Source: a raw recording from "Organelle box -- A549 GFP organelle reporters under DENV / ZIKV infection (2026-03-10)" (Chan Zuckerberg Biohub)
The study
Live A549 human lung adenocarcinoma cells, each well carrying one GFP-tagged organelle marker, were imaged in 3D every 6 h on a spinning-disk confocal under four conditions: two uninfected replicate wells, Dengue virus and Zika virus. The collection allows organelle markers and label-free cell appearance to be compared with and without infection.

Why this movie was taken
It is one field of an uninfected control well (B4); other fields with this marker come from control well A4, Dengue well C4 and Zika well D4. Left: GFP-tagged SLC3A2, a plasma membrane marker, as a maximum projection that may not span the full cell depth, shown with gamma 0.7 and fixed contrast; the brightest parts can saturate. Right: label-free phase, one plane, reconstructed from brightfield. Scale 0.353 µm per pixel. There are only 4 frames, at 0, 6, 12 and 18 h after the first, so cells can move, divide or detach unseen between them. No virus was added here and no channel reports infection. Bleaching, drift and focus are uncorrected. Fields of one well may overlap and are not independent replicates.

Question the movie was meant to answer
Without virus, what happens over 18 h to the cells' number, shape and arrangement and to the SLC3A2 signal, if anything, as a baseline for the infected wells?

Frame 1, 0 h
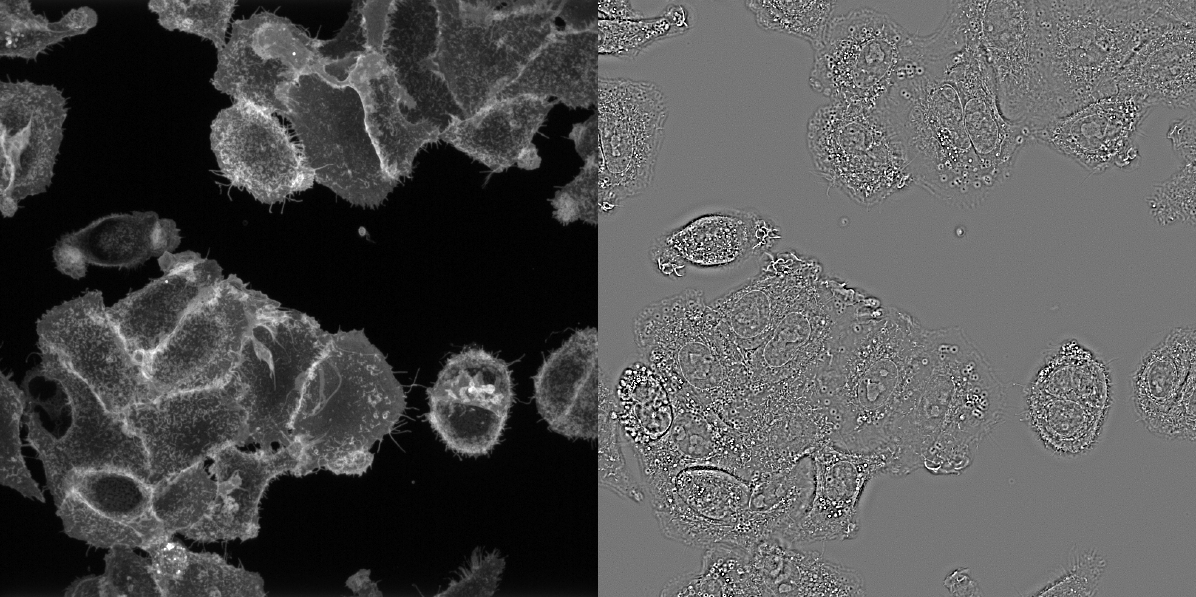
These A549 cells, a lung adenocarcinoma line, grow as loosely cohesive epithelial islands, and most display GFP-tagged SLC3A2 at their surface. SLC3A2 (CD98 heavy chain) is known from other work to escort amino-acid transporters such as LAT1 to the plasma membrane and to interact with integrins, linking nutrient uptake to adhesion and growth (PMC10562705). With no virus added, this well asks how much cell number, shape, contacts and SLC3A2 distribution change over 18 h by themselves.

The culture is subconfluent, covering a little over half the field, with two large islands, a few isolated cells or pairs, and open substrate to spread into. SLC3A2 outlines the cells and decorates short, microvillus-like projections on their upper surfaces. It looks strongest along cell contacts, where adjoining or overlapping membranes add up in projection, so this need not mean local enrichment. At free edges, cells extend thin lamellae and fine spikes, probably filopodia or retraction fibres; similar threads bridge a gap between neighbours in the upper island.

Most cells are flat, with nuclei and nucleoli visible in phase. A compact spindle-shaped cell above the lower island has dim SLC3A2 over its body, about a third of its neighbours' level, and brighter protrusions at both ends. At that island's margin, a granule-rimmed body holds what look like two nuclei, and SLC3A2 is almost absent over it except for a faint line between them. It is probably a close pair of cells with little tagged protein, or one whose upper membrane lies outside the projection; its granules might also mean stress. Healthy-looking and unusual cells thus coexist without infection.

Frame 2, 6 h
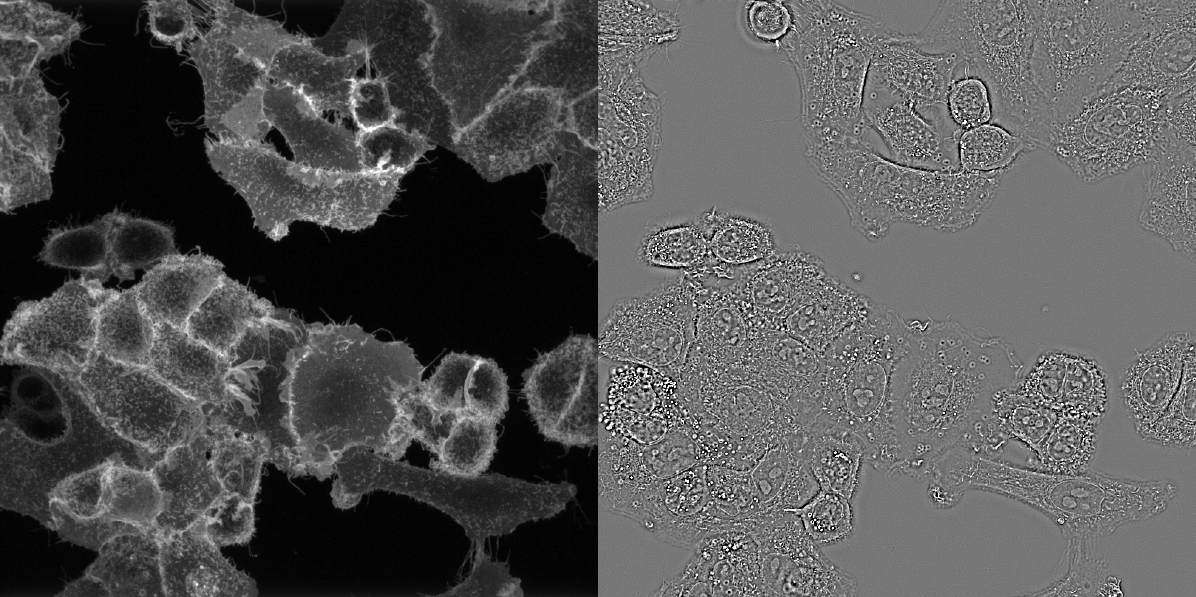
The culture is growing and rearranging, with many cells apparently having divided in the interval. The spindle-shaped cell above the lower island has been replaced by two closely apposed cells, most likely its daughters, which keep its dim SLC3A2. The pattern recurs within the islands: two adjoining compact cells replace a single cell at the lower island's free margin, a domed cell near its base has become a contacting pair, and three nuclei near its top have become five smaller-celled neighbours. In the upper island, two broad neighbours have given way to a compact rounded pair and two contracted cells beside it. A rounded cell at that island's upper edge could be mitotic or loosely attached; mitosis itself fell between frames.

The lower island's broad flat cell now touches a compact cluster of four cells, where a tight body with at least two nuclei was separated from it by a gap. Filopodia-like spikes already pointed across that gap, so spreading and migration probably closed it, while division enlarged the cluster. An elongated cell not seen before also touches the island and stays tethered by SLC3A2-coated threads to a cell at the field edge, from whose direction it probably came. Nearby, SLC3A2-rich sheets and fibres fan over a neighbour, suggesting active membrane overlap.

Cells now cover nearly two thirds of the field. SLC3A2 per covered area is essentially unchanged. The granule-rimmed body persists, its signal gap more clearly split into two nucleated halves, which favours a living, low-SLC3A2 pair over one dying cell.

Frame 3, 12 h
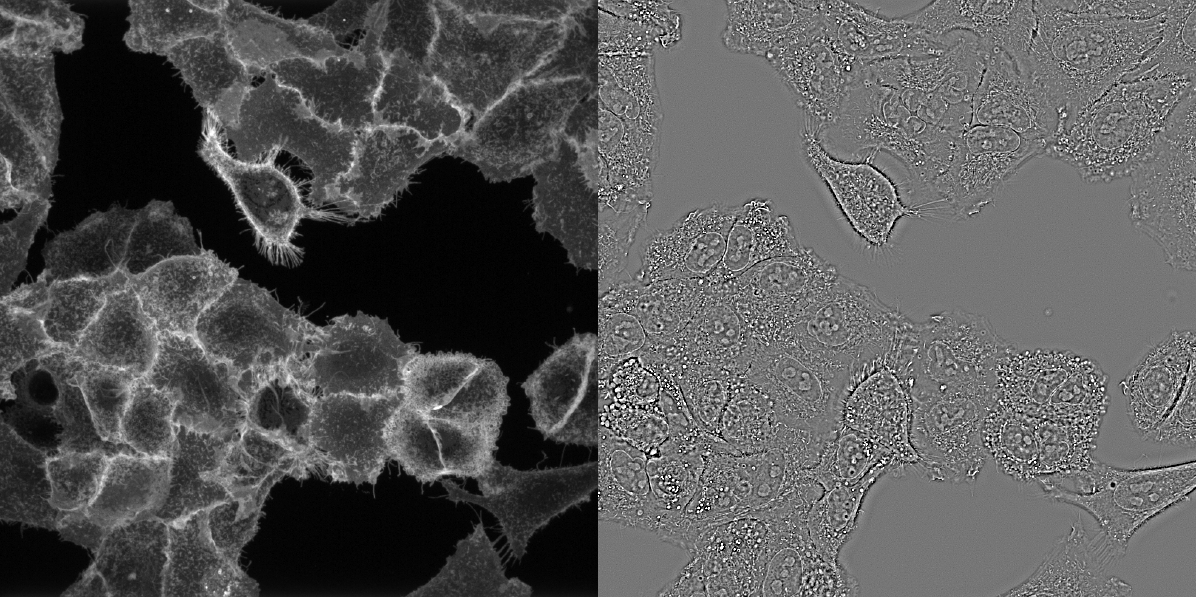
The islands are becoming more epithelial and continuous as recent daughters re-spread, while other cells contract. The pair above the lower island has flattened and joined it, still dim in SLC3A2; since its cells are now flat, cell height no longer explains this, and they probably carry less tagged protein. The upper island's compact pair now appears as spread, nucleated cells, strengthening the reading of both as post-mitotic. The two contracted cells beside that pair have also spread, but their nuclei are clustered lobes rather than smooth ovals, perhaps from faulty chromosome segregation, which is common in cancer lines. The lower island's broad flat cell is now two cells sharing an SLC3A2-lined contact, probably a division completed between frames.

The broad cell at the upper island's lower edge has apparently contracted into a compact spindle. Its fans of SLC3A2-coated threads, roughly over its former footprint, are probably retraction fibres, membrane tethers left at old adhesions. A second, formerly flat cell inside the lower island has likewise contracted, with spiky edges and no clear nuclear outline. The spindle cell at 0 h preceded a pair, so both could be pre-mitotic, but interphase cells losing adhesion also round and leave retraction fibres (PMC10165398). The spindle's stronger SLC3A2 outline probably reflects gathered membrane.

The four-cell cluster has enlarged from about 1,050 to 1,650 µm² and closed into one smooth-edged, granule-rimmed colony with SLC3A2-lined internal contacts. The elongated cell has shifted away from the lower island, and the low-SLC3A2 granular pair persists as two distinct bodies.

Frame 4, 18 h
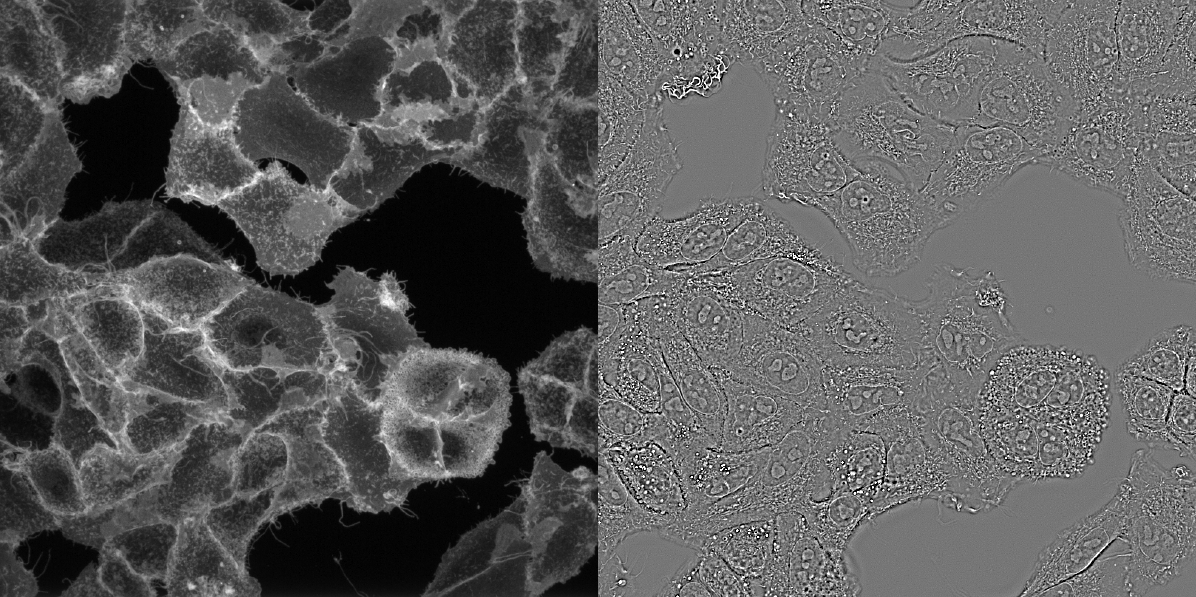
The culture is still proliferating and closing open substrate, and the contracted spindle cell now supports the pre-mitotic reading at 12 h. Two spread, nucleated cells sharing an SLC3A2-lined contact occupy its place, most likely daughters that re-attached and rejoined the upper island, although a migrating neighbour could explain one of them. The second contracted cell, inside the lower island, has also given way to spread cells, with apparently one more nucleus there than before. The detached pair at the opposite margin has become about four cells with cross-shaped contacts, suggesting both divided. Cells have bridged part of the gap between the upper island and its neighbour, and they now cover about 80% of the field.

The granular four-cell colony, in contrast, has neither spread nor shrunk: it keeps its rounded outline and about the same footprint (near 1,680 µm²) as island cells flatten against it, probably because its cells hold one another more strongly than they pull on the substrate. The low-SLC3A2 pair has lost most of its coarse granules and shows two broad nuclei with nucleoli, so its granular state was apparently reversible, while its signal gap remains. The two cells with lobed nuclei also persist, still spread. Long SLC3A2-coated fibres curve over the lower island, probably filopodia or retraction fibres on overlapping cells.

SLC3A2 remains at surfaces and contacts without an overall change. Over 18 h, this uninfected baseline therefore includes growth, crowding, transient contraction, granularity, lobed nuclei and stable cell-to-cell differences in SLC3A2, none of which alone would indicate infection.

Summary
A549 cells grow as an epithelial sheet by spreading on the substrate, rounding or contracting, dividing, and re-spreading against their neighbours. SLC3A2, known from other work to support amino-acid transport and to interact with integrins (PMC10562705), stays on the surface throughout, marking contacts, microvillus-like projections and fibres. At 0 h, islands and isolated cells are separated by open substrate. By 6 h, a spindle-shaped cell and several island cells have been replaced by close pairs, the lower island has met a compact cluster that now contains four cells, and an elongated cell has joined. By 12 h, recent pairs have flattened into the islands, a broad cell has probably divided, two cells have lobed nuclei, and two cells have contracted, one leaving SLC3A2-coated threads. By 18 h, spread cells occupy their places, a detached pair has become about four cells, and the sheet covers more substrate. Divisions are inferred, since none was caught in progress.

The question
The movie answers this partly. Without virus, coverage rises from about 54% of the field at 0 h to 64, 70 and 80% at 6, 12 and 18 h. Nuclei, counted by eye and including cells cut by the edges, rise from roughly 35 to between 55 and 60. Islands become more crowded and continuous, and individual cells pass through compact or spindle shapes before flattening. SLC3A2 remains at surfaces and contacts, and its mean level over cell-covered area stays within about 4% of the starting value, so total signal grows mainly because cells cover more area; local brightening probably reflects folded or overlapping membrane. Three other uninfected fields, two of them from the other control well, also gain coverage over 18 h, while their mean SLC3A2 rises by about 7 to 17%. Migration across the field edges prevents a true proliferation rate, and projection, saturation and possible bleaching prevent a firm claim about protein amount. These fields do not show whether infected cells differ.

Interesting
First, cells differ in SLC3A2 level, and the difference can outlast division. The spindle cell at 0 h and the pair that replaces it stay at about 0.3 of their neighbours' level in all four frames, including when flat. The granule-rimmed pair is lower still, and its gap persists at 18 h after most coarse granules have gone. Low tag expression passed to daughters could explain this; confidence is moderate for the spindle lineage and lower for the granular pair. An independent membrane dye, an antibody to total SLC3A2 and full z-stacks would test it.

Second, the four-cell cluster grows from about 1,050 to 1,650 µm² between 6 and 12 h, closes into a rounded, granular colony, and then stays near 1,680 µm² at 18 h while neighbours flatten. It may be a clone with strong cell–cell tension or weak substrate adhesion. The arrest of spreading is clear, the cause uncertain; E-cadherin and paxillin imaging with myosin inhibition could separate these.

Third, neighbours may divide nearly together: the detached pair goes from two cells to about four between 12 and 18 h, and two upper-island neighbours give way to four cells by 6 h. Related human cancer cells have correlated cycle lengths in other work (PMC7018508), but with many divisions per interval here, chance could suffice and confidence is low. Imaging every 10 minutes with a nuclear reporter would test it and also show whether the lobed nuclei follow a faulty mitosis.

